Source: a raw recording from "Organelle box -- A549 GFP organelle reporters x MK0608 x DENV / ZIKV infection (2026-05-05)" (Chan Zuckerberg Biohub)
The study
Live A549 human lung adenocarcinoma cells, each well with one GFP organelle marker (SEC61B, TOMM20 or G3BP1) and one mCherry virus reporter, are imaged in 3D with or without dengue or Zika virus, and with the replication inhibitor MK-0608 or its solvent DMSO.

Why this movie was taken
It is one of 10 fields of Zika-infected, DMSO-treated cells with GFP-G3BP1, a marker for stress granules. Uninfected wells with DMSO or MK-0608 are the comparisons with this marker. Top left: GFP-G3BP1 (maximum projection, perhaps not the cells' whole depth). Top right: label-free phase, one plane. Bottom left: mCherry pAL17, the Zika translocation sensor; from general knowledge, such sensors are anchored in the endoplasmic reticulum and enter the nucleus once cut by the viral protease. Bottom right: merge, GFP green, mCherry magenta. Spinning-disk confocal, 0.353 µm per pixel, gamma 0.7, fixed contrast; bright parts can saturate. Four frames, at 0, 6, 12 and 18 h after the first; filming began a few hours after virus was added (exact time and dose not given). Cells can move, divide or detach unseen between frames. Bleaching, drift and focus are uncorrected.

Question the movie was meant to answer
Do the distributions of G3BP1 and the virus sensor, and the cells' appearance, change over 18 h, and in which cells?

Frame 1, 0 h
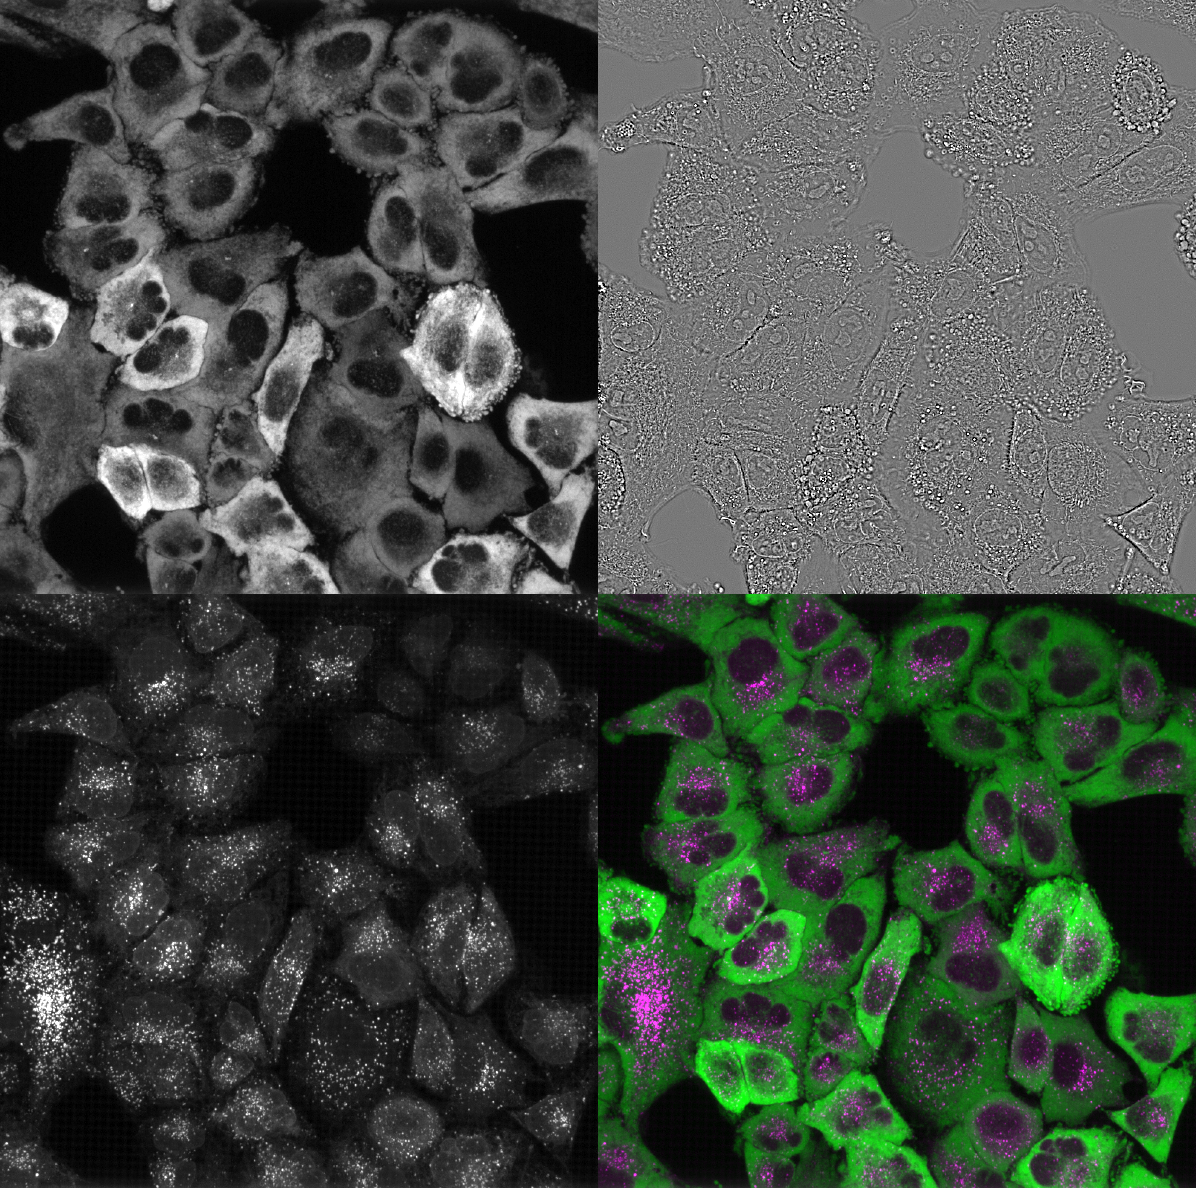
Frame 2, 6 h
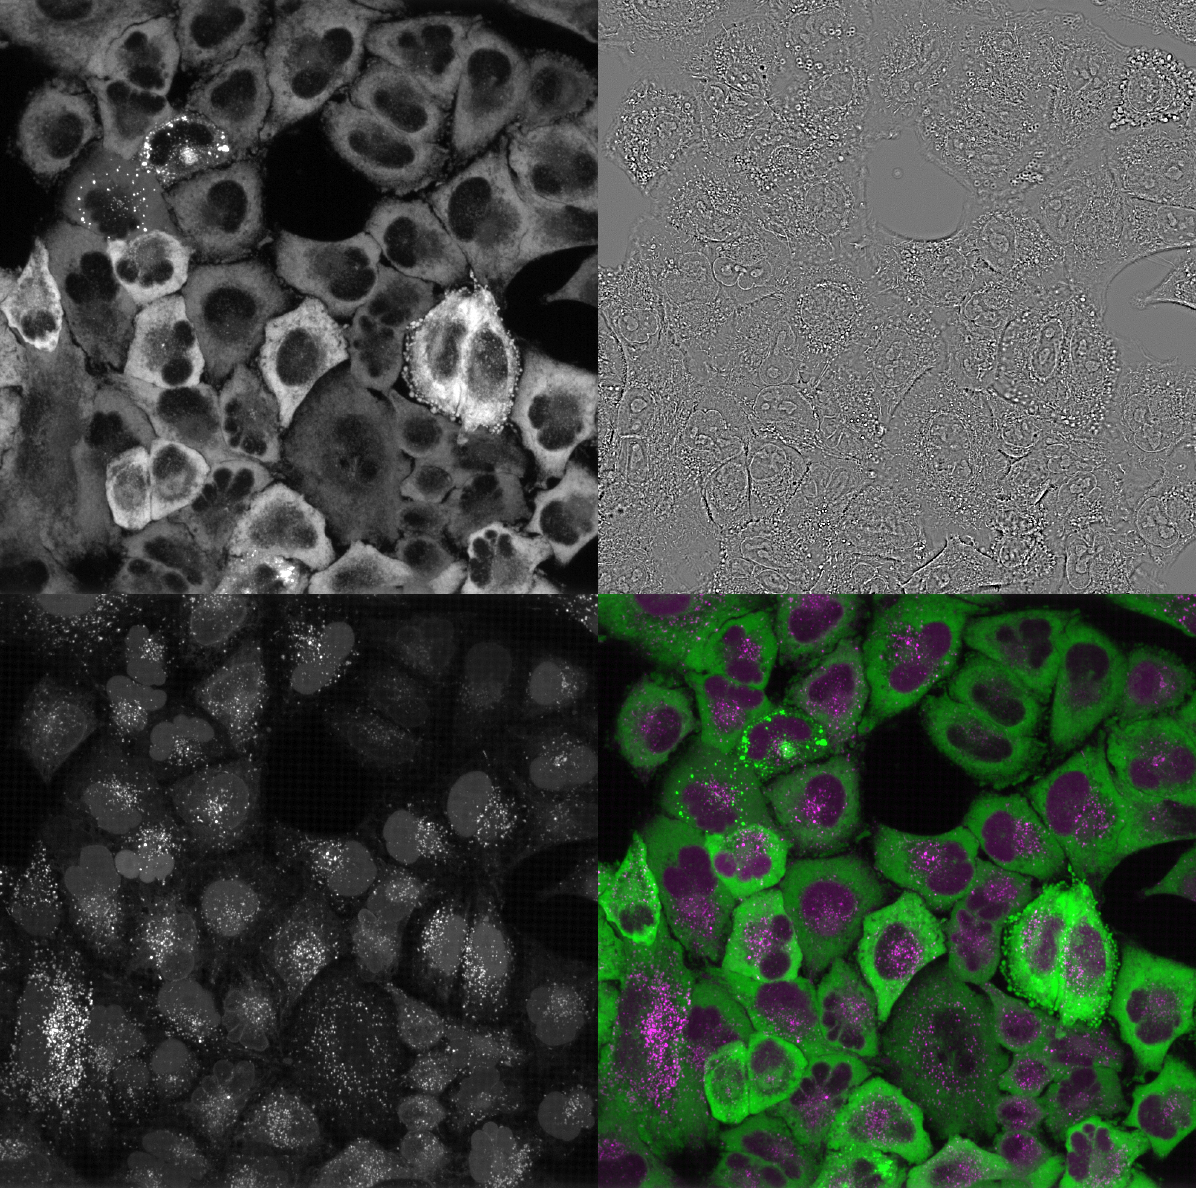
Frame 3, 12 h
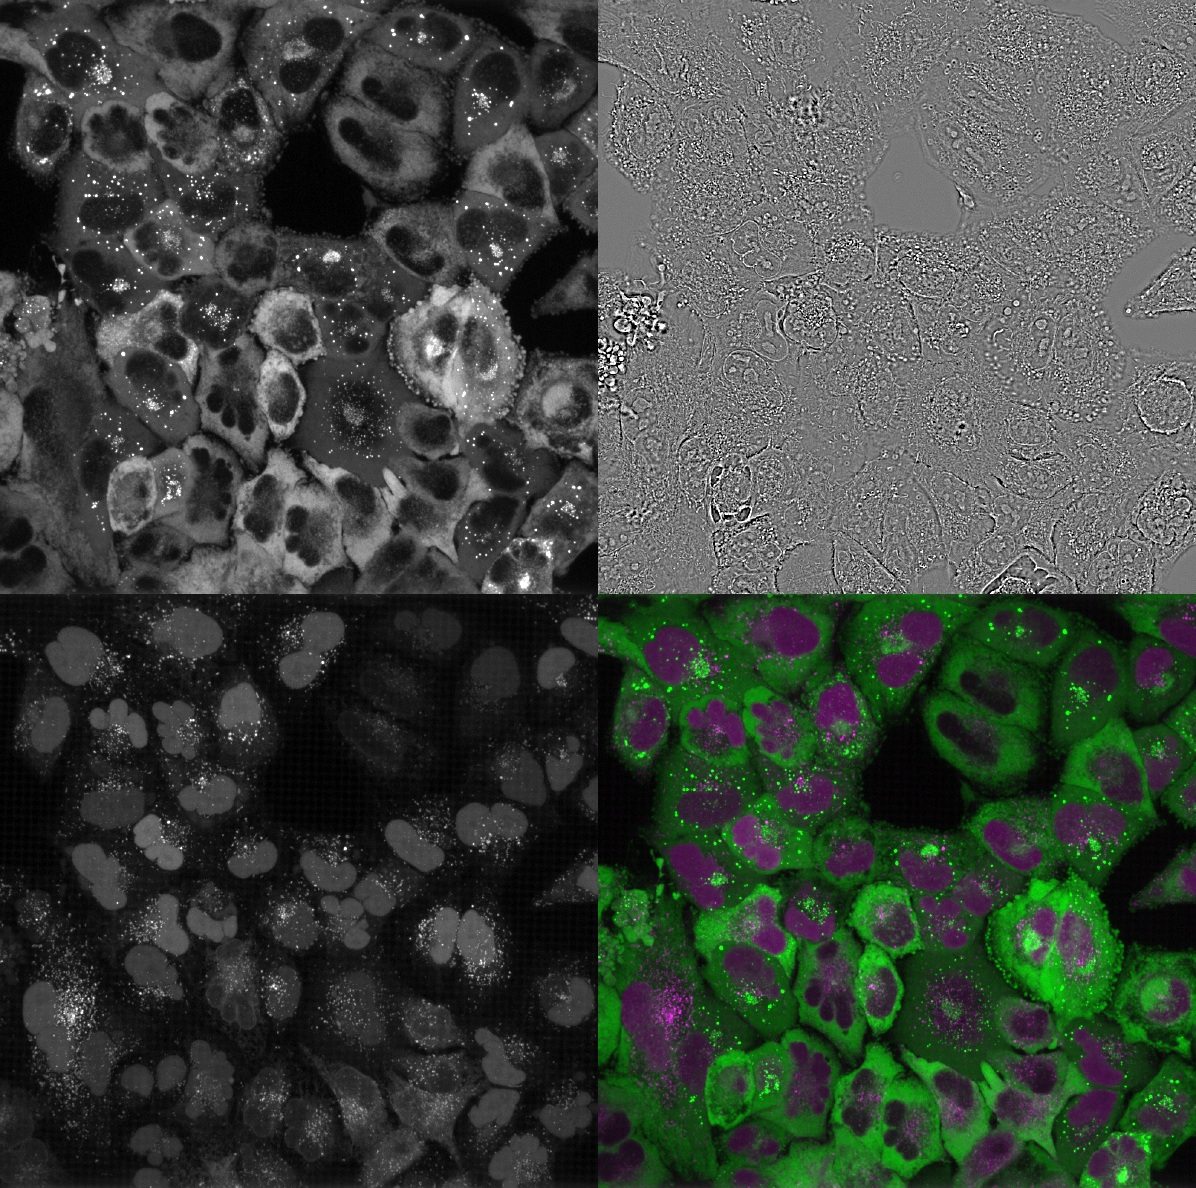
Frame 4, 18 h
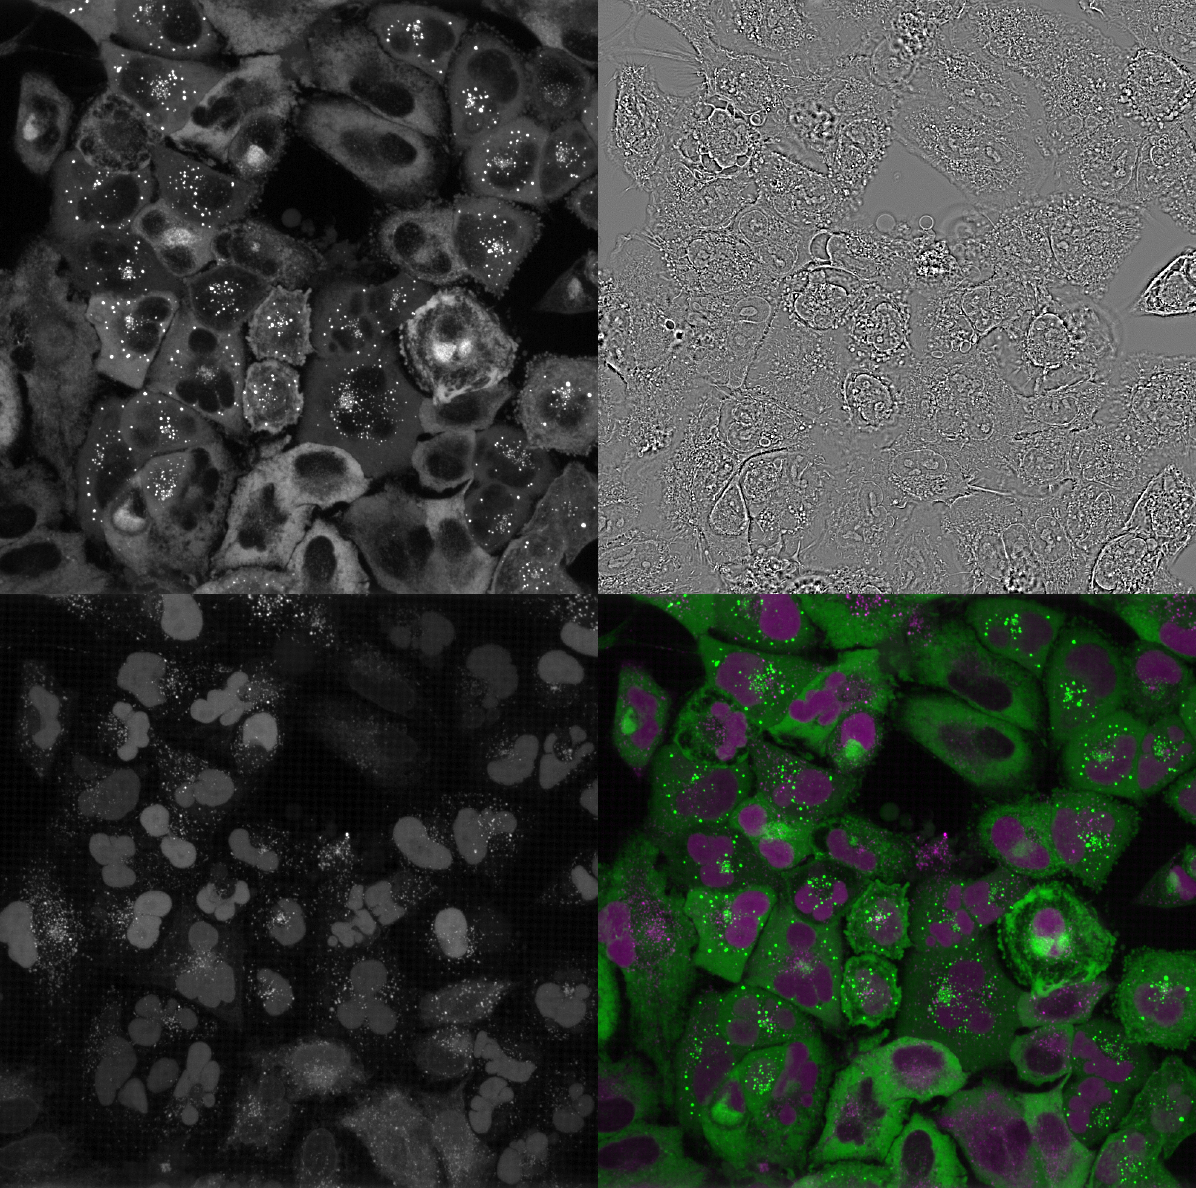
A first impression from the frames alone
Dense continuous G3BP1 mass beside the nucleus, distinct from discrete foci. Several cells concentrate G3BP1 in one broad, dense body pressed against or between nuclear lobes. The bright pair shows it from 12 h, and at 18 h it is a compact double mass or a crescent in the lower-left cell. It has no visible granular substructure and often comes with few scattered foci, so it looks like a second kind of G3BP1 redistribution. It could be cytoplasm displaced by a viral ER compartment, G3BP1 recruited to that compartment, an aggresome-like body, or a thick region stacked up by projection. Zika gathers ER into perinuclear replication compartments in other work, but this movie has no marker for them.

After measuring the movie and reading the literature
Infected cells gather G3BP1 beside the nucleus
In a Zika-infected culture of lung cells, some cells gather the stress-granule protein G3BP1 into one dense body against the nucleus, a look not seen in three uninfected films, but what the body is remains untested.

What is untested comes first. The identity of the bodies needs viral, ER and centrosome markers, z-slices and a free fluorescent protein. None is available, and the published evidence on G3BP1 at Zika replication sites is split.

What is seen: GFP-G3BP1 normally fills the cytoplasm of A549 cells and is dimmer beside the nucleus. In the Zika well some cells reverse this, with one dense body, round, double or crescent-shaped, in a nuclear indentation or between lobes. All three named cells show it. At hand-picked points the centre was brighter than its surroundings in 14 of 14 bodies and 0 of 17 controls. Bodies occur in 3 of 3 Zika fields and, by eye, in 0 of 3 uninfected movies. All Zika fields come from one well and two overlap.

An unseeded test was less kind. Bright cytoplasm wedged between nuclei makes smooth islands in uninfected wells too, 53 in 12 frames. Only above a contrast of 2.2, a cut chosen afterwards, did they differ: 0 of 53 uninfected, 12 of 54 in Zika fields at 12-18 h, of which several are wedges by eye. Only 5 of the 14 hand-picked bodies exceed the uninfected maximum; the bright pair and crescent do not, partly because a second body or bright neighbour lies close. I therefore claim presence, not frequency.

The description "distinct from foci" is not established. Interiors are as smooth as cytoplasm at this resolution, but the ranges overlap with focus clusters, and only 6 of 17 bodies had almost no foci nearby. One body with foci is present at 6 h. One cell seems to lose foci and keep its body; two seem to go from body to foci (identity inferred).

Maximum projection does not sum slices, so thickness alone is unlikely, but it can merge a layer over the nucleus and blur can exaggerate contrast.

I favour G3BP1 in or around the viral ER compartment, at about 45%. One-sided replication clusters form in about 80% of Zika-infected A549 cells by 24 h, and G3BP1 was found with dsRNA in Huh7 (PMC6613768). Against this, G3BP1 was not enriched in replication organelles in RNase L-knockout A549, SG proteins left Zika polysomes, and 2 of 14 bodies have almost no sensor nearby. Crowded stress granules (25%) and displaced cytosol (18%) remain.

The nearest paper opened is PMC6613768. What is left as new is the single smooth body seen live in A549 beside granules. No paper comes with the record.

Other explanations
1. Merged or unresolved stress granules crowded beside the nucleus, about 25%. For: focus clusters occupy the same place, intermediates exist, 11 of 17 bodies have 5 or more foci nearby, interior smoothness overlaps that of some focus-cluster seeds. Against: several bodies have almost no foci.
2. Passive displacement: cytosol compacted between a viral compartment and nucleus, or in a late, rounding cell, about 18%. For: bright-pair cell is round with ragged periphery, and bright cytoplasm wedged between nuclei scores up to 2.15 in uninfected cells. Against: 5 of 14 hand-picked bodies exceed that; cells that look flat also have bodies. A free protein was not imaged.
3. Aggresome of misfolded GFP-G3BP1 without virus recruitment, about 8%. For: position, shape. Against: not seen in bright uninfected cells. Overlaps with the best explanation, since the viral cluster is described as aggresome-like.
4. Projection or thickness, about 4%. A maximum projection shows the brightest slice and does not sum slices, so stacking alone should not do it. It can bring a bright layer above or below the nucleus into one picture, and blur dims thin regions, so the ratio may be exaggerated. Uninfected cells processed the same way show the opposite gradient. Not excluded without z-slices.
Bleaching, drift and gamma cannot make a local body; saturation hides interior detail in a few 12 h bodies.

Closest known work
Nearest: PMC6613768 (opened, passages): fixed Huh7, 1 day after ZIKV; G3BP1 co-localizes with dsRNA, partly NS5, and E, and co-fractionates with replication complexes. Left as new here: a single smooth juxtanuclear body, live, in A549, next to cells with granules. Not new: virus-linked G3BP1 redistribution.
PMC13288479 (opened, passages): aggresome-like one-sided ZIKV/WNV clusters at the MTOC in A549. Same cell, virus, place, time. G3BP1 used only as SG marker, in WNV; the Fig. 2J caption (G3BP1, dsRNA, NS3) suggests a related image.
PMC10830107 (opened, passages): ZIKV in RNase L-knockout A549, SGs in 10% of cells, G3BP1 not enriched in replication organelles. Contrary result, other genotype, fixed at 24 h.
PMC5531678 (opened, passages): ZIKV gathers TIAR at perinuclear RNA/NS1 sites in Vero; cites JEV capsid/Caprin-1 sequestering G3BP1 near the nucleus.
PMC11637433 (opened, passages): SG proteins depleted from ZIKV polysomes, fewer G3BP1 puncta. Contrary.
PMC10754076 (opened, term search): flaviviruses gather ER into perinuclear main compartments, live; no G3BP1 passage.
PMC8699624, PMC12282152 (not opened; abstract starts): toroidal ZIKV viroplasm with microtubule core; arterivirus recruits G3BP1 to replication sites without SGs.

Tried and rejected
Four automatic detectors all also picked bright cytoplasm wedged between nuclei or bright cells beside dim ones, in uninfected wells too. None gives a valid count of cells with bodies; a check separates conditions only above a cut chosen afterwards. A first seeded test let control seeds slide to bright cell edges, giving control ratios as high as the bodies; it was replaced by fixed seeds. mCherry inside bodies is uninterpretable because nuclei overlap. One or two focus-cluster seeds missed the foci and read smooth. Not run: z-slices, free fluorescent protein, viral/ER/centrosome markers (absent from the movie), blinded scoring. Field 4_6 and four other uninfected fields not opened (limit of five).

